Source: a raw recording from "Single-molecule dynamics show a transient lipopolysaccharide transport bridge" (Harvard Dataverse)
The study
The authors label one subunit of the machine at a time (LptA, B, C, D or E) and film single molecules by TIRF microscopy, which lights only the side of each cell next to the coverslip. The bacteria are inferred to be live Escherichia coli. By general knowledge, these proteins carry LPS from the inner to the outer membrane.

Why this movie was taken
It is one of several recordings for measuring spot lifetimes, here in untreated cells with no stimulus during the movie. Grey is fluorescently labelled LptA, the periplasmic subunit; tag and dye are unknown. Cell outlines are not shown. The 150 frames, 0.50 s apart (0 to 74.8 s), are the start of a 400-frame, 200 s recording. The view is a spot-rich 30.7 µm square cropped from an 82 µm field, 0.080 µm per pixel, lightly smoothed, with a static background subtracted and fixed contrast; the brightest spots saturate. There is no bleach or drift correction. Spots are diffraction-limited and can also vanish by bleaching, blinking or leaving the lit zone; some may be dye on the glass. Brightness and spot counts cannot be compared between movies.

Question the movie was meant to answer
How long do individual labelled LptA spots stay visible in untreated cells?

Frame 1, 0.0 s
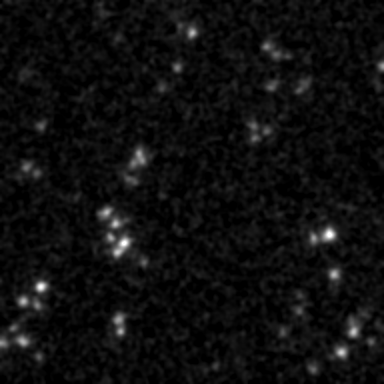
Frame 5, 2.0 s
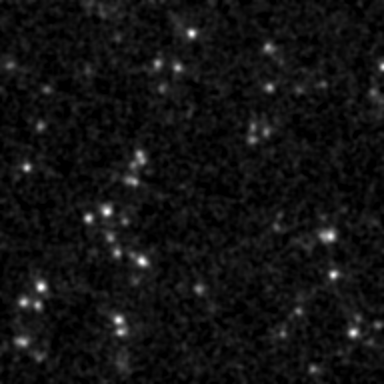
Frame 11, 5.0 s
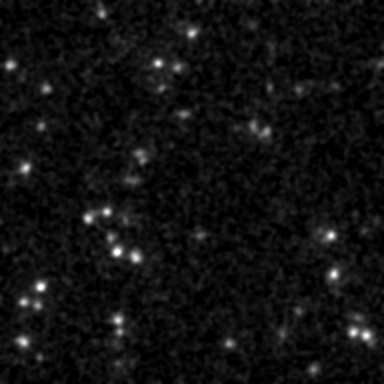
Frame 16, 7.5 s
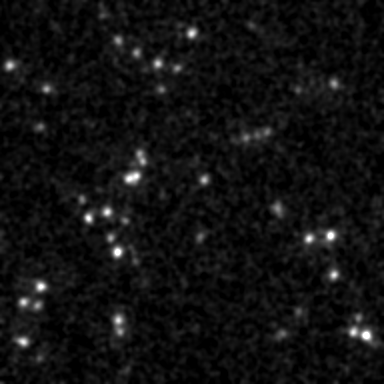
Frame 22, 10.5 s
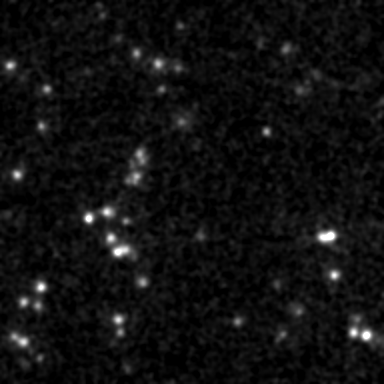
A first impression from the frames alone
Dim, almost permanent sites in several regions receive brief bright visitors and then return to the dim level. Seen: the lowest-right site of the upper row is weak from 2 s, bright at about 46.7 to 57.2 s, and weak again in the same place at 74.8 s. The right-of-centre pair's upper-right site is bright at 8.5 and 12.6 s and weak in most other sheets. A very faint site left of the right-hand group is brighter at 55.2 s. The notes described this pattern only above the crowded cluster; its recurrence in separate regions makes it less likely to be a local accident. Inference: a stable population of dim sites may act as docks on which further LptA binds briefly, for example by end-to-end stacking. Alternatives are dim dye deeper in the evanescent field, which would also bleach more slowly, autofluorescence or glass-bound dye, and static background subtraction lowering the signal of permanent spots.

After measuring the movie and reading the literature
Some dim LptA spots brighten; docking unproven
Two of the five dim spots named really brighten and fade at one fixed point, but most brightenings at the other three are separate nearby spots or not clearly co-located, and whether lasting dim spots attract extra visits depends on what they are compared with.

LptA is the soluble periplasmic part of the machine that carries lipopolysaccharide across the cell envelope. The first reader proposed that dim, lasting LptA spots act as docks that briefly receive more LptA. The decisive controls (unlabelled cells, bare glass, raw data, varied illumination depth) were not available, so the cause is untested.

Two of five named sites behave roughly as described. The upper-row spot goes from about 50 to 140, then 198, then about 103 units, so it does not return to its immediate earlier level. The added light is centred 0.1-0.6 pixel from the dim spot. The right-of-centre spot stays near 100 with one rise to 233, offset 0.5 pixel by local baseline, although a cruder measure gave 2.2 pixels. Synthetic offsets are recovered to 0.2-1.0 pixel.

The others do not carry the claim. The faint site is absent for 20 s, and its later brightenings lie 0.28 and 0.52 µm away. Above the crowded cluster, one episode may be co-located; the other four fitted lie 0.3-0.6 µm away. Among 21 persistent sites brightness runs from 28 to 247, and 10 of 15 dim ones show no episode.

Are dim sites favoured? Against nearby random points, yes when pooled: 11/59 LptA sites versus 68/810 (p = 0.016), though one of four movies goes the other way and LptB and LptC lean the same way. Against places a transient spot had already occupied, the answer changes with the gap required between visits: 22% at 2 s, 13% at 10 s and 8% at 20 s, compared with 19% at dim sites. Short gaps count re-detections of one molecule; long gaps shorten the search. A stricter threshold shows no significant LptA enrichment. I therefore claim neither enrichment nor its absence.

What is seen is that stationary transients recur at fixed places in all six movies measured, 17-26% versus 3-6% at displaced points. I infer that the two real episodes are fluctuation of one dye, movement in depth, or a second labelled molecule at or beside the same machine. Dim emissive states are documented for rhodamines (PMC10821931), but the dye here is unknown. LptA forms oligomers in solution, though a truncated monomeric LptA supports growth (PMC5575297). Nothing here singles out stacking.

Sparse stills created part of the pattern by hiding displacements. The source paper could not be opened, and the record does not mention it. The idea remains possible but weak.

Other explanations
1. End-to-end docking of LptA on dim LptA. For: excess of +75 to +100 is about one more spot, co-centred at two sites; enrichment over random points and over the 20 s-gap baseline. Against: no enrichment over the 2 s or 10 s baselines or at the stricter threshold; LptC and LptB lean the same way against random points (pooled p = 0.24); light microscopy cannot tell stacking from two adjacent machines. About 10%.

2. Dye photophysics or depth change. For: same centre and width, ramp at (267,131), changed end level at (162,88), recurrence that falls with longer gaps as re-detection of one molecule would (though the window also shortens). Against: two plateaus need several states; the dye is unknown. About 35% for the two sites.

3. Second labelled molecule at the same or adjacent machine, without stacking. For: fixed-place recurrence, plateaus. About 40% for the two sites.

4. Separate neighbours read as one site: shown for the faint site's two later episodes and most episodes above the cluster.

5. Glass dye or autofluorescence as the dim population: untested.

6. Global illumination or focus change. Against: correlations of (162,88) with other sites run from -0.35 to 0.41 without consistent sign; 0.41 with one bright site counts weakly for it.

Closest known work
Nearest opened: PMC5575297 (passages read). It cites LptA's head-to-tail oligomers in solution and shows that a truncated monomeric LptA still supports growth. Same: the LptA-LptA contact invoked. Differs: no live single-molecule imaging. Left as new: only an unproven hint of second visits at two dim sites.

PMC10821931 (passages read): rhodamines fluctuate between bright and dim emissive states. Same: one dye can give dim and bright levels. Differs: not in cells; dye here unknown.

PMC10794137 (passages read): describes the LptF/C/A/D bridge; no brightness data in the passages.

PMC12738788, PMC10208570, PMC13742822 (word searches): nothing relevant.

PMC10842706 (source): could not be opened; its title reports a transient bridge.

PMC8727689: search extract only.

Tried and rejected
My earlier draft called the dim sites 'not enriched' against previously occupied places. A check showed that this depends on the gap and threshold chosen, so the claim was withdrawn. A first test mixing bright and dim sites gave 9/279 main-movie events within 1.5 px versus about 0.9% expected, and 7.9% versus 1.3% in other4; it was not relied on because noise of bright sites can pass as events, but it leans the reader's way. A check returned no output and was rerun. Whole-movie-baseline offsets are biased by ~1 px drift and were replaced. The first synthetic control was badly placed and was replaced. Could smoothing, background subtraction or excerpting produce it? Sparse stills did produce part: they hid the neighbour offsets and the faint site's 20 s of absence. Smoothing can merge neighbours closer than the spot width. A static background subtraction can lower permanent spots but cannot create a time-varying co-centred rise. The median used to define sites and the 75 s excerpt limit how permanence can be judged; the spot-rich crop is selected.

